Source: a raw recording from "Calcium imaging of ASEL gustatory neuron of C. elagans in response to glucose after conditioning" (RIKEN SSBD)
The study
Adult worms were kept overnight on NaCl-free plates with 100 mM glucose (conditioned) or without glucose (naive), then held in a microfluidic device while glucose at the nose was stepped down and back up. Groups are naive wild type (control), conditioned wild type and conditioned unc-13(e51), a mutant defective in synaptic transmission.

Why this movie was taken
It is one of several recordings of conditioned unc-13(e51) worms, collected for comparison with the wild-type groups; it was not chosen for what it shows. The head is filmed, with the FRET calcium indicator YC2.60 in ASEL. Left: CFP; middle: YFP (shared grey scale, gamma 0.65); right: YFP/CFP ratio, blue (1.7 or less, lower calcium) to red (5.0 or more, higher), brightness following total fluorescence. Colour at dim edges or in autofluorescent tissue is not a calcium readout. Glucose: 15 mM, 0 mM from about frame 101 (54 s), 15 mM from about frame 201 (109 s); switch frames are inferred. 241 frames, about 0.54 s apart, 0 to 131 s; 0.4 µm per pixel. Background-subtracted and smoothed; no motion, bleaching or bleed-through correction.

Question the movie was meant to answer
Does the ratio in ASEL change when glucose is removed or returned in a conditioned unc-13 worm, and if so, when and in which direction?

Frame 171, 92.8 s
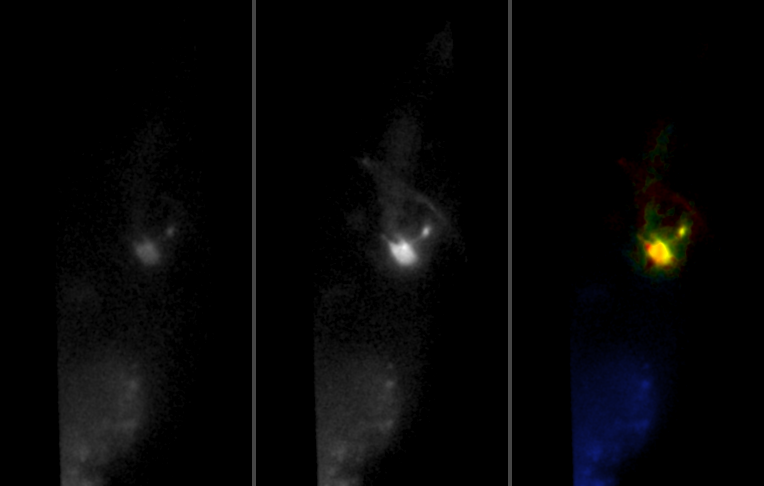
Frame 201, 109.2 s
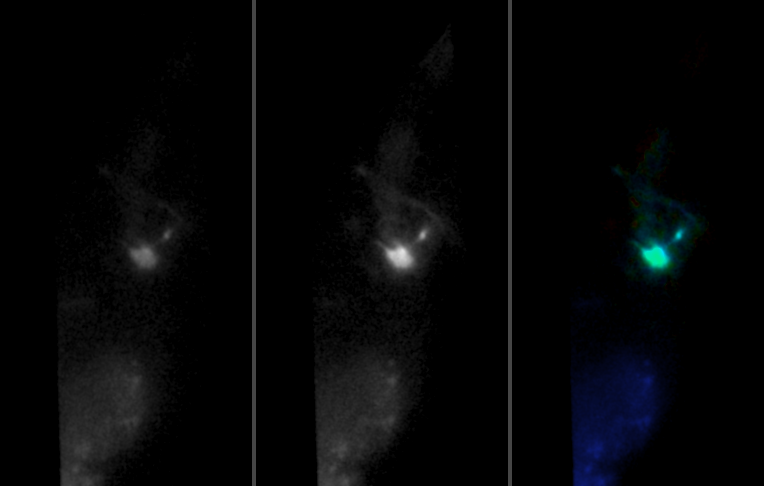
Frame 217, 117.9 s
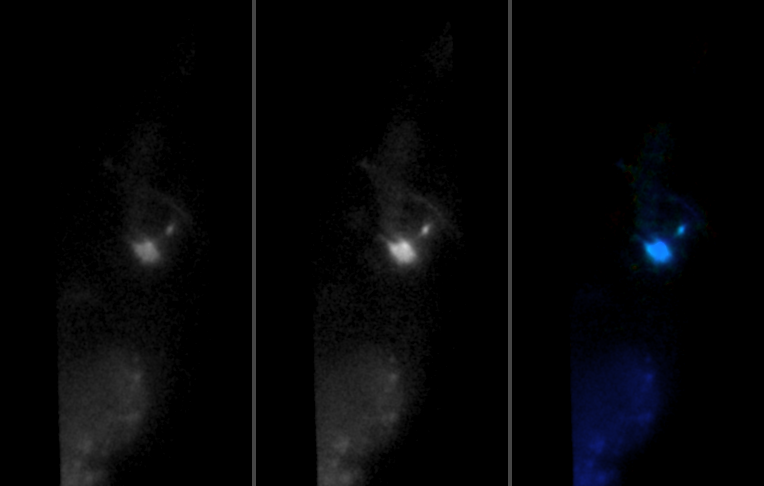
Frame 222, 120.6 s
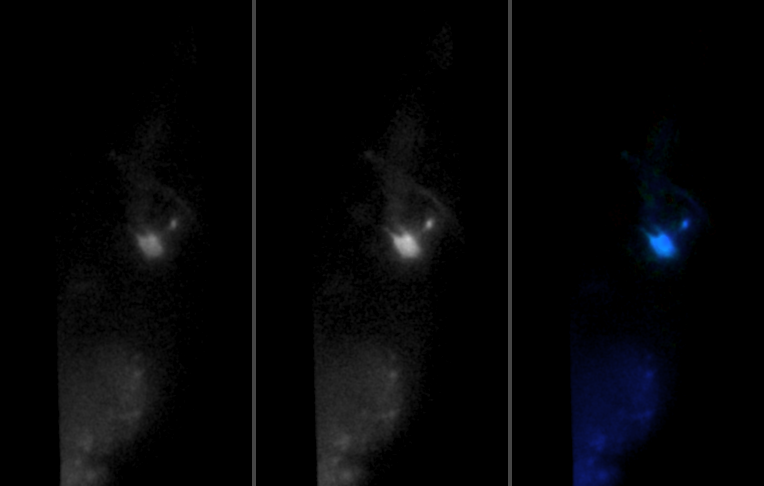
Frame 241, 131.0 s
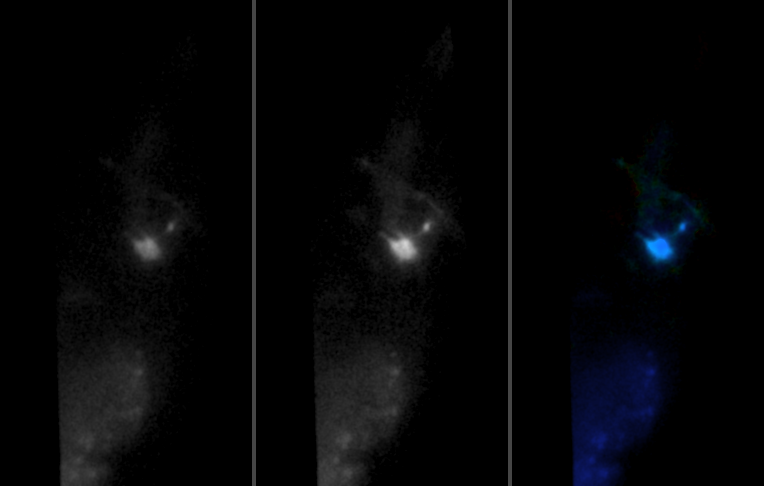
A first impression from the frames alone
ASEL's raised calcium state collapses about 5 s before the inferred glucose return and decays straight through it. Frames: the soma ratio is still above 4 at about 103.7 s. It turns down at about 104.3 s, is near mid-scale by 106.4 s and about 2.8 by 109.2 s, then eases to about 2.1 by 117.9 s. CFP brightens while YFP dims, the head is still and the tissue behind keeps its ratio, so calcium very probably falls. No new step or bend marks frame 201. Inference: either the depolarized state ended by itself, as a regenerative state drifting below its holding threshold could do, or glucose arrived early in this trial. If it ended by itself, the duration of the OFF response is set partly by the cell and the fall cannot be used as a glucose-ON response here. The notes record that two other unc-13 worms fall only a second or two after the same nominal time and that one conditioned wild-type worm also ended early, which makes a shared timing error less likely.

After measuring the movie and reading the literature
Taste neuron's calcium falls before sugar nominally returns
In one worm, the calcium that a taste neuron held high while glucose was absent began to fall about five seconds before glucose was due back; the recording cannot tell whether the cell switched itself off or the glucose came early.

What cannot be decided comes first: no dye or valve record shows when glucose reached the nose in this trial, so self-termination and early glucose both remain open.

The fall itself is real. In this conditioned unc-13 worm ASEL responded to glucose removal at frame 102, peaked near 4.9 and sagged slowly to about 4.1. At 103.8 s (103.6-104.0, frame 191.2) the ratio left that plateau and decayed, tau 5.5 s, to about 2.0, passing 2.80 at the nominal return. CFP rose 33% while YFP fell 9%, the process swelling followed, the gut ratio drifted little and the head barely moved. Display processing makes absolute ratios approximate but would not create opposite abrupt changes.

Timing elsewhere: 3 of 5 other worms turn down at frames 201.9-202.5, supporting the nominal return; 1 of 5 (conditioned WT_12) ends at 174.7; one oscillates and cannot be assigned. Falls that recover inside 0 mM occur in 3 of 5, and in WT_10 and UNC13_12 they are reciprocal with steps of 0.5 px or less. ASEL calcium can therefore drop with no programmed glucose change, in both conditioned wild type and unc-13. That favours self-termination, but only to about 50%.

Evidence against it is specific. This worm has no earlier dip. Its fall goes straight to a level below its own 15 mM baseline, as the glucose-locked falls do, whereas recovered falls stop higher. A simulated self-termination to the 15 mM baseline followed by glucose at 201 would show a bend in 82% of runs; none is seen. The interval from removal response to fall, 48.9 s, is near the stated 50 s, whereas others run about 53.7 s. Early glucose therefore stays at about 42%.

The first reader took the missing bend as informative. It is not evidence for self-termination: glucose cutting off a cell already decaying to the same floor would leave no bend (detected in 5% of simulations). Final falls in main, WT_12, UNC13_8 and UNC13_12 share tau 5.4-5.6 s, WT_10 4.3 s, which suggests clearance after influx stops; that mechanism, like a regenerative state, was not tested. All-or-none ASEL depolarization to NaCl is known (PMC6401061).

The source paper (PMC10503759) reports the average: calcium stays high at low glucose and drops on return. What is left as new is the single-worm irregularity, not a mechanism. This trial's fall should not be used to time the glucose-ON response. A dye-marked switch, or a longer glucose-free period, would decide it.

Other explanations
1) Glucose reached the nose about 10 frames early in this trial, about 42%. For: full, unrecovered fall to the post-glucose level with no second step at 201, where a check says a floor change would usually show; the OFF-to-fall interval is 48.9 s, near the stated 50 s, while other worms run about 53.7 s, so a wall-clock second switch would land within about 1 s; switch frames are inferred. Against: a 50 s clock from the OFF response predicts about 105 s, later than 103.6-104.0, and it needs this trial timed unlike 3 of 5 others. 2) Slight early mixing tipping a cell near threshold, about 5%: untestable here. 3) Motion, focus, bleaching or processing, about 1%: opposite channel changes, stable gut ratio, steps of 0.8 px or less. 4) Synaptic inhibition, about 2%: release is largely lost in unc-13; peptides not excluded. A regenerative state versus a drift of sensory transduction cannot be separated.

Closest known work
PMC10503759 (opened), nearest: same cell, stimulus and data; average high state ended by glucose return. Left as new: early endings and interruptions in single worms. PMC6401061 (opened, parts): all-or-none EGL-19-dependent ASEL depolarization to NaCl, lasting through NaCl application and repolarizing after it; cites RMD bistability; different stimulus, and no ending under a constant stimulus in the parts read. PMC8429449 (opened, passages): ASEL desensitization on NaCl exposure, not significantly reduced in unc-13(e51); a reduced response, not an abrupt switch-off. PMC7704255 (abstract only): mentions plateau potentials in ASE and RMD. PMC6602206 (abstract only): AWCon and RMD membrane models.

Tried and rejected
Motion as a valve marker: no displacement at 191 or 201 in main (a check failed on a library argument). Bend test: with all frames free, the main fall prefers a bend at 224 or 209-210 (dAIC -8 to -11), so it is not a perfect single exponential, probably from slow baseline change. Log slopes steepen after 201 in main (5.9 to 4.0 s with floor 1.98); on matched windows the late/early ratio is 0.83-0.99 in main, 0.96-1.29 in UNC13_8 and UNC13_12, 0.76-1.12 in WT_10: depends on the floor, so a small glucose effect at 201 is not excluded. The OFF response is not at frame 102-103 in every worm by the 4-SD criterion: UNC13_4 108, UNC13_12 100, WT_12 99 (largest rise 108, 103, 99). Mid-plateau falls fit shorter taus (1.4-3.9 s), so 'one shared tau' holds only for final falls. Correction: my earlier note that UNC13_12 moved at its mid-plateau fall confused frame 69 with 69 s; motion there is 0.5 px or less. WT_12 moved up to 3.9 px late in its fall and UNC13_4 up to 3.2 px in its dips; WT_10 has two touching bright bodies, so its ROI identity is less certain. The ratio also wanders in 15 mM (WT_12 2.12-3.14, WT_10 2.59-3.56), so dips are not special to 0 mM. The zigzag count in a check mixes sag with falls and was not used as a rate. Ten searches found no closer report.

